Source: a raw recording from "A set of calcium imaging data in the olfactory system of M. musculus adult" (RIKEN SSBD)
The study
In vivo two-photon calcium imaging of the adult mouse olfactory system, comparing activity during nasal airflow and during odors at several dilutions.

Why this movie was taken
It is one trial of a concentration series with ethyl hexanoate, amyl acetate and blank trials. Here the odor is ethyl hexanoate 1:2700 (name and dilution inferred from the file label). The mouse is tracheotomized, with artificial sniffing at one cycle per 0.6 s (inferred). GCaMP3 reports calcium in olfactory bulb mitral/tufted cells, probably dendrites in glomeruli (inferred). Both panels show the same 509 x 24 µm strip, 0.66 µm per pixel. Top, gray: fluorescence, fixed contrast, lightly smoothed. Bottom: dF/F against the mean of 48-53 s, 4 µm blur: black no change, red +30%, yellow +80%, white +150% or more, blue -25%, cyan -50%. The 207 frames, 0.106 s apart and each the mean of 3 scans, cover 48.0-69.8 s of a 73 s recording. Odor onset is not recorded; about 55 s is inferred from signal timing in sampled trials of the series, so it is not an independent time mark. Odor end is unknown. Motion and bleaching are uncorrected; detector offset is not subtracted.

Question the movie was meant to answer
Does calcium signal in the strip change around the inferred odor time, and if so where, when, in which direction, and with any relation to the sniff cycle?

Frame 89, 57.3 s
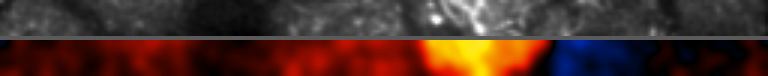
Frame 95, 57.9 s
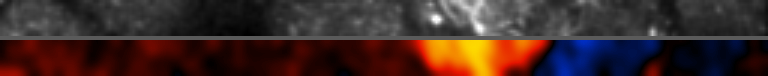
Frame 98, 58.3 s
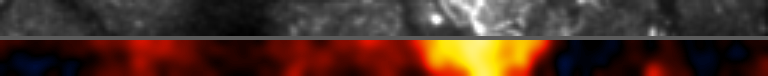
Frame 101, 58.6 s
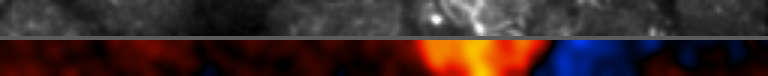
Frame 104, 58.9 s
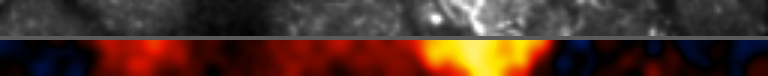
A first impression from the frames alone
One glomerulus-sized patch builds up slowly during odor and outlasts it by several seconds. The frames show almost no change in this patch when the first glomerulus fires at 55.1 s. It then steps up with the sniffs from about 56.5 s, reaches about 20% by 58.9 s, varies between about 11 and 22% while the first glomerulus slowly fades, peaks at 28% (about 45% in its core) at 61.9 s, and decays over about 3.5 s. The rise stays inside a patch boundary and the no-odor trial lacks it. Onset, build-up and decay are all slower than in the other two odor-excited glomeruli, so GCaMP3 kinetics alone cannot explain it. Possible causes (inference) are sensory neurons with slow cumulative activation, odor lingering in the mucus, gradual disinhibition through short-axon or periglomerular cells, or external tufted recruitment. A late, persistent response beside prompt ones means the glomerular pattern for this odor changes identity over seconds.

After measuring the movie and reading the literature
Late-responding smell patch surges when odor ends
While two nearby patches of a mouse's smell center switch on at once to a fruity odor, a third climbs slowly, responds less to the strongest of three concentrations, and jumps again in all three trials at about the moment the odor seems to end.

What cannot be tested comes first: no odor valve, airflow, inhibition or sensory input was recorded, there is one trial per dilution in one mouse, and dilution runs with file number. The cause is therefore open.

What is seen is solid. Two glomeruli fire on the first sniff of ethyl hexanoate 1:2700. A third patch crosses threshold almost 2 s later, climbs over several sniffs, peaks at +29% at 61.9 s and decays with a time constant of 1.6 s. The first reader's description holds. In-plane drift, scatter and frame averaging do not produce it, and indicator kinetics cannot.

The other movies change its meaning. The climb appears in 3 of 3 ethyl hexanoate trials and not in the one blank; amyl acetate gives a slight decrease. The strongest odor gives the weakest climb: 0.055 at 1:300 against 0.135 and 0.151 at 1:2700 and 1:8100. The two weaker dilutions are not separable, so this rests on one of three. Still, slow accumulation or lingering odor alone predicts the reverse.

The peak is a separate event. In 3 of 3 trials the patch jumps between 61.1 and 61.8 s, near the collapse of the strong glomeruli, which I take as odor end. Each jump exceeds every jump found without odor. But in the movie under study, non-responding regions jump by nearly as much (gray 0.07-0.14 against 0.16), so there a strip-wide event contributes; at 1:300 the jump is clearly local (0.42 against at most 0.08).

Its sniff timing also changes. In 3 of 3 trials its rhythm moves from slightly ahead of a reference patch to well behind it, a shift not seen in the blank or amyl acetate.

My best account, about 45%, is late or weak excitation restrained by inhibition that grows with concentration and is released at odor end. Against it, glomerulus 2 is nearly silent at 1:8100 while the patch still climbs and jumps, so it is not the only source. A glomerulus preferring lower concentrations, swept through them as odor clears, or slowness already in the sensory axons, is not excluded.

Each ingredient is known: slow facilitating input (PMC8059884, a check, the nearest), responses that fall with concentration (PMC11908152), slow and OFF responses in mitral cells (PMC4219419), OFF responses in juxtaglomerular neurons (PMC3578271). What is left as new is their combination in this one glomerulus. The source paper was not readable and may plot these trials. This is a lead, not a result.

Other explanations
1. The falling odor tail passes through this glomerulus's preferred lower concentration, with sensory adaptation giving the ramp (about 22%). For: smallest response at the strongest odor; half-fall slightly later at 1:300 (63.58 s vs 63.16 s). Against: the rise is no later at the 27-fold higher concentration (61.14 s vs 61.46 s). Needs a concentration trace; not excluded.
2. Slowness and jump already in the sensory input (about 18%). For: facilitating glutamate input is published. Against: a blocked high-affinity glomerulus should burst at first sniff, as glomerulus 2 does to amyl acetate. Needs input imaging; not excluded.
3. Airflow change or odd sniff at valve switching causes the jump (about 10%). For: regions that barely respond jump too at 1:2700 and 1:8100. Against: absent in those right-hand regions at 1:300, where the patch jump is largest; no such jump in the blank. Does not explain the climb.
4. Slow accumulation or lingering odor alone (about 4%). Against: the strongest odor gives the weakest climb; low-pass filtered glomerulus 1 fits poorly (R2 0.48-0.69) and peaks at 60.8-61.5 s.
5. Depth drift, motion, bleaching, scatter (about 1%). Against: checks. Depth has no structural channel to check.
GCaMP3 kinetics alone cannot give a 1-3 s delay: neighbours with the same indicator rise within a sniff.

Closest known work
Nearest: PMC8059884 (passages read), glutamate imaging on mitral/tufted dendrites: slow facilitating, adapting and suppressive glomeruli, prolonged ones after offset; glutamate and calcium match. Same: slow build-up beside prompt glomeruli. Differs: there, higher concentration recruits slow responses in weakly responsive glomeruli; here the highest of three reduces and delays one.
PMC11908152 (passages read): nearly half of mitral/tufted glomeruli rise then fall with concentration; the model needs interglomerular inhibition. Same: weaker at high concentration. Differs: no odor-end jump in the passages read.
PMC4219419 (passages read): mitral cells show slow rise, slow decay and occasional OFF responses; none in almost 1000 tufted cell-odor pairs. Differs: cells, not one glomerulus across dilutions.
PMC3578271 (passages read): OFF responses in juxtaglomerular neurons, tied to offset by varying duration. Differs: cell type; no ramp.
PMC3610170 (passages read): offset responses can come from sniff bursts in awake mice. Differs: sniffing here is artificial and steady near 1.67 Hz, though sniff amplitude was not recorded.
What is left as new: slow climb, odor-end jump and late sniff timing together in one glomerulus across three dilutions.

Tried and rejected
In-plane drift, saturation, repeated frames: rejected. Scatter from glomerulus 2: the dark gap rises in fraction but only about 0.005 in absolute intensity. Low-pass filtered glomerulus 1: poor fit. Projection and averaging: each frame is the mean of 3 scans (0.106 s) and panels are smoothed (4 µm blur in colour); this lowers peaks and correlates adjacent frames (residual r 0.33-0.42), but cannot make a 2 s delay or a 1.6 s decay, and my traces use gray as well as colour. The excerpt (48-69.8 of 73 s) contains the whole event. Method control: no 5-sd onset in the blank, prompt onsets in glomeruli 1 and 2. Dropped claim: a concentration order across all three dilutions, since 1:2700 and 1:8100 overlap. The blank is not flat: end, right and far-right patches rise by 0.15-0.22. An unlisted dilution could not be opened.

